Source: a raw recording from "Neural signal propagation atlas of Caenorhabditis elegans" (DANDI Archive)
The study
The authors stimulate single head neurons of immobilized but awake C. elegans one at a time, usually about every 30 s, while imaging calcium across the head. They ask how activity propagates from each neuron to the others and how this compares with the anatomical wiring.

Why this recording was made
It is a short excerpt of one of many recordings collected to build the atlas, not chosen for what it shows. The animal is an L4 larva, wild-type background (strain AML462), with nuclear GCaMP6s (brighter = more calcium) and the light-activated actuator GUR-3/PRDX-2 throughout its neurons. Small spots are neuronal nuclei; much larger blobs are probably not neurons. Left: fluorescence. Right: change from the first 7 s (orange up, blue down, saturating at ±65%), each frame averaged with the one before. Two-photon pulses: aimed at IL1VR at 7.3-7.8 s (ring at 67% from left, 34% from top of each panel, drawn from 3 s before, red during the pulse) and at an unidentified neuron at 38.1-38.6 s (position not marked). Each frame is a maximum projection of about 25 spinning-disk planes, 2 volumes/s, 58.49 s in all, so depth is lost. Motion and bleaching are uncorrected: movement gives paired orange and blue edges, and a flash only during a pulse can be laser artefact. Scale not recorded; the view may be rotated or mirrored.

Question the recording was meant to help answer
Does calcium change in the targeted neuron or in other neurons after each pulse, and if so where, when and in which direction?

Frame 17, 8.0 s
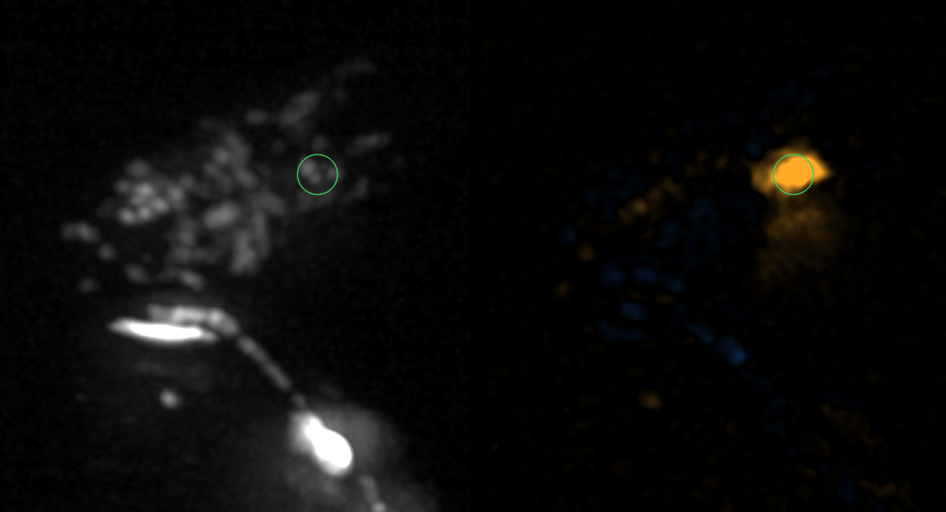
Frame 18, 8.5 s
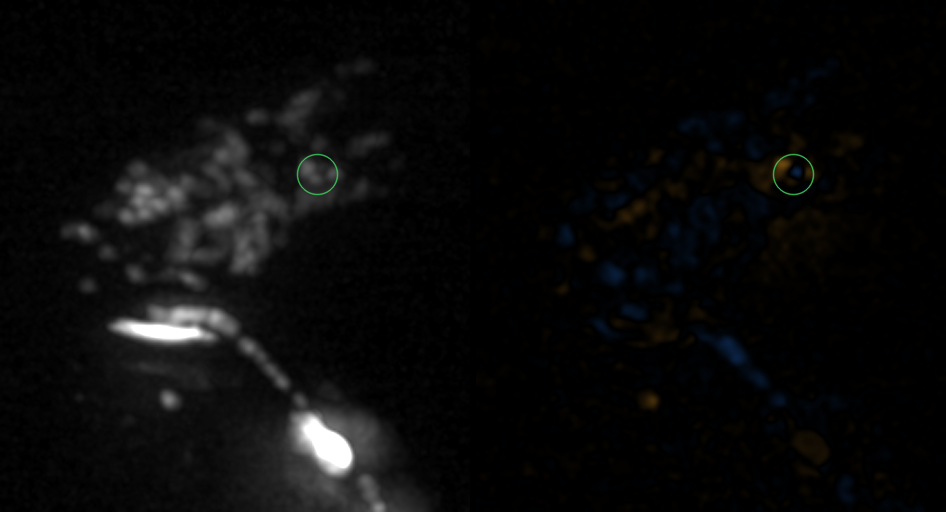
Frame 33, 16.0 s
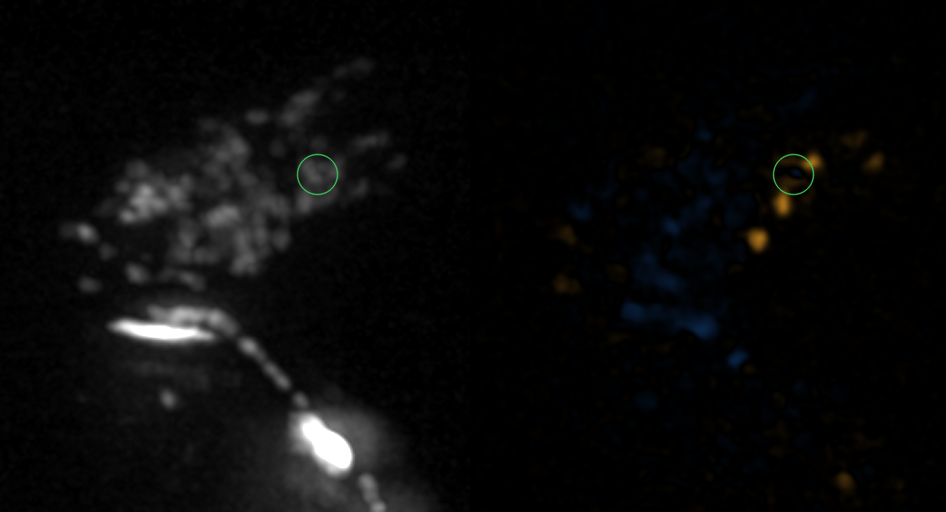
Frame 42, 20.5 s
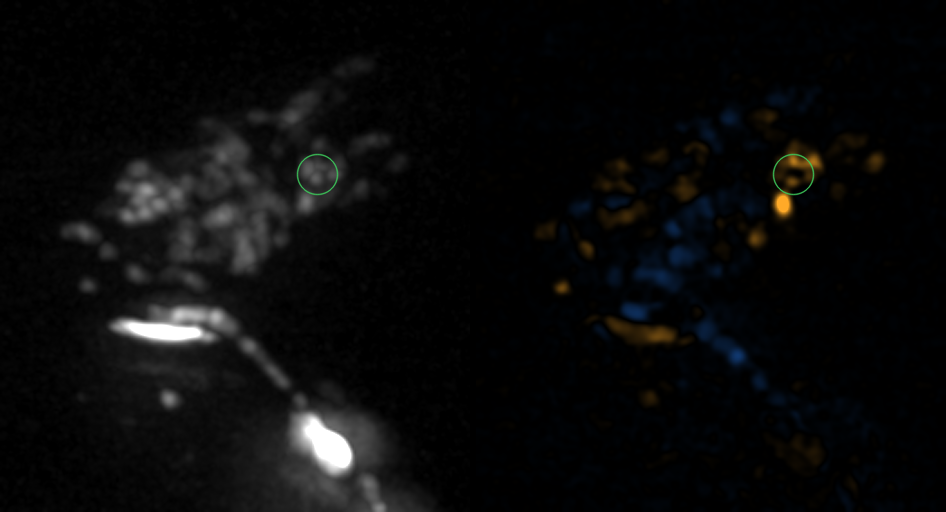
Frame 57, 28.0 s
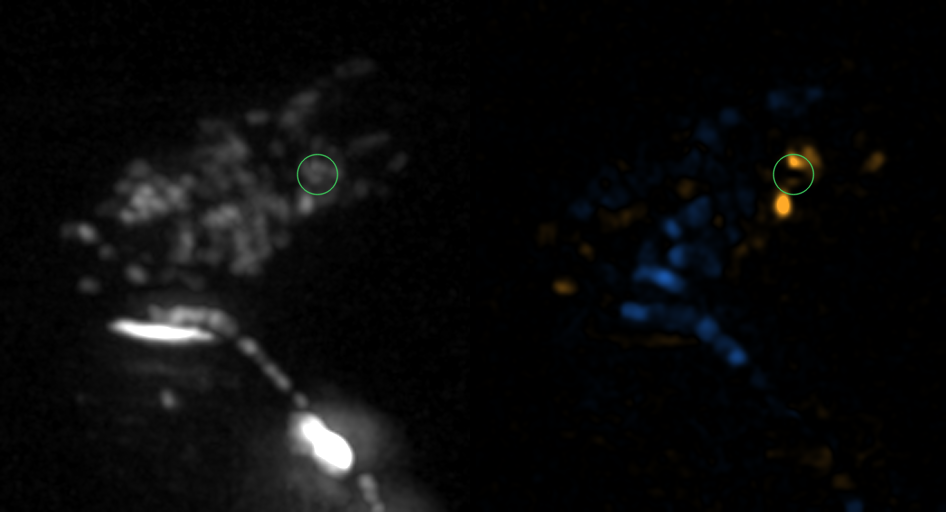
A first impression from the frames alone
Staggered recruitment of marginal neurons 3-8 s after the pulse, not in order of distance. Seen: after the flash is gone, the nucleus on the target's anterior flank rises first (about 11 s). A nucleus several cell widths behind along the margin follows (13-15 s), then the nearer one between it and the target (about 15.5-16 s), and last a nucleus at the target site's edge (from about 16 s, peak near 25 s). They are compact, strong and mostly unpaired with decreases, so calcium is likelier than movement. Inference: a farther cell leading a nearer one argues against simple outward spread from the beam (stray light, diffusing peroxide), although cells could differ in sensitivity and depth is lost. A multi-second delay is long for fast synapses alone. Peptide signalling, slow GUR-3/PRDX-2 activation with cell-specific thresholds, or a spontaneous sequence remain possible. One trial cannot tie it to the pulse.

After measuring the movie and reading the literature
Neurons near a laser target light up late
In one trial in one worm, after a half-second laser pulse aimed at a head neuron, six nearby nuclei brightened one after another over about 2 to 12 seconds, and the order did not follow distance from the laser; what caused it is untested.

What cannot be tested here comes first. There is no second IL1VR pulse, no long pulse-free recording, no depth, and no unc-31 or actuator-free animal. The cause and mechanism of this event, and whether its order repeats, are therefore open.

The observation itself holds, in one trial. After the flash ended, six compact nuclei around the IL1VR site rose in turn, with half-rise times of 9.1, 11.7, 13.7, 14.0, 16.2 and 19.4 s. Five are secure; the earliest is weak. The nucleus well behind the target preceded the nearer one in all 120 bootstraps. The targeted spot dimmed by about a third, as bleaching would produce, and recovered without a prompt rise.

Could processing have made this? Maximum projection hides depth and favours dim marginal nuclei, where a given change looks larger. With brightness-matched controls, locality weakened but survived at two of three thresholds (p=0.020, 0.045, 0.142), and by absolute change five near nuclei and no far ones responded. The two-frame averaging applies only to the right panel, which was not measured. Drift was a fraction of a pixel. The excerpt leaves only 7 s of baseline, so a spontaneous sequence cannot be excluded.

A pulse link is favoured but not shown. In three later windows of this worm, none of 26 near nuclei rose. Over five usable movies, 26 near responses followed eight pulses, against 3 in eight comparison windows, though those windows follow real pulses and may hide onsets. Two pulses gave no responder, and locality was not significant after AQR or RIMR.

The claim about order must be narrow. In this trial, farther-first pairs outnumbered nearer-first ones 8 to 5; over all six pulses with near responders it was 20 to 26. Only one other movie showed late, spread-out, partly farther-first recruitment. CEPDR's neighbours rose almost together, and M5's rose strictly near to far.

The interpretation is thus partly supported. The order speaks against a slow outward front in this trial. It does not rule out stray light or a quickly diffusing product acting on cells of differing sensitivity (established knowledge and inference). Network relay fits as well. Peptide signalling has no specific support.

The nearest paper opened is the source, PMC10632145, which says most close neighbours do not respond and reports variable downstream responses. TWISP, also opened, leaves the actuator's mechanism open. What remains new is a description of one recruitment order.

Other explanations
Spontaneous sequence in a coupled group: about 24%. Three quiet later windows in this worm argue against it, but these are short.

Movement, focus or projection: about 3%. Different onsets and decays, drift a fraction of a pixel and a flat neighbour argue against; no depth data.

Flash, or frame averaging: about 1%. The flash is gone by 8.5 s, and traces came from the left panel, which is not frame-averaged.

Simple distance-ordered front: not favoured here, but the first reader's inference goes too far. Stray light is instantaneous and a small diffusing molecule would cross these distances well within the delays (established knowledge, not measured), so either could give an order set by cell sensitivity.

Peptide signalling: included above at 5%; nothing here is specific to it.

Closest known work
Nearest opened: PMC10632145. Same: strain, method, dataset; evoked downstream transients, variable per trial, and a check on close neighbours. Differs: the passages read pool pairs and give no per-trial order or IL1VR example. Left as new: only the description of this one order.

PMC11228852, TWISP (opened). Same: actuator and indicator; GUR-3 transients have rise and fall times like odour responses, mechanism open. Differs: passages read show no neighbour sequence.

PMC9521893 (not opened, abstract): GUR-3 mediates H2O2 signalling in I2, with PRDX-2 essential; no targeted stimulation described.

PMC4408612: tried, unavailable. Searches in checks found nothing closer.

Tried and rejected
Drift, ROI size and unmixing do not remove the rises, although unmixing residuals were large (5.5-6.3 counts rms). 'Never ordered by distance' was rejected as a rule: among near responders, pairs with the farther cell first against the nearer first were 8:5 IL1VR, 2:4 CEPDR, 0:1 RIMR, 4:10 AQR, 6:3 OLQDL, 0:3 M5, in all 20:26 with 4 ties. Unmatched locality p-values (RIMR 0.127, the rest 0.045 or less) were weakened by brightness matching. My first version counted CEPDR as clearly staggered; its spread is 1.5 s, so it was dropped. It also called rec_16073228 free of responders: a check, with a longer window, found 6 late risers for SIBDR and 1 for RIAR, none within 34 px. Second-pulse comparison: quiet, but aim unknown and no flash found. Gradual blue decline across many nuclei fits bleaching or slow drift and was not counted as inhibition.

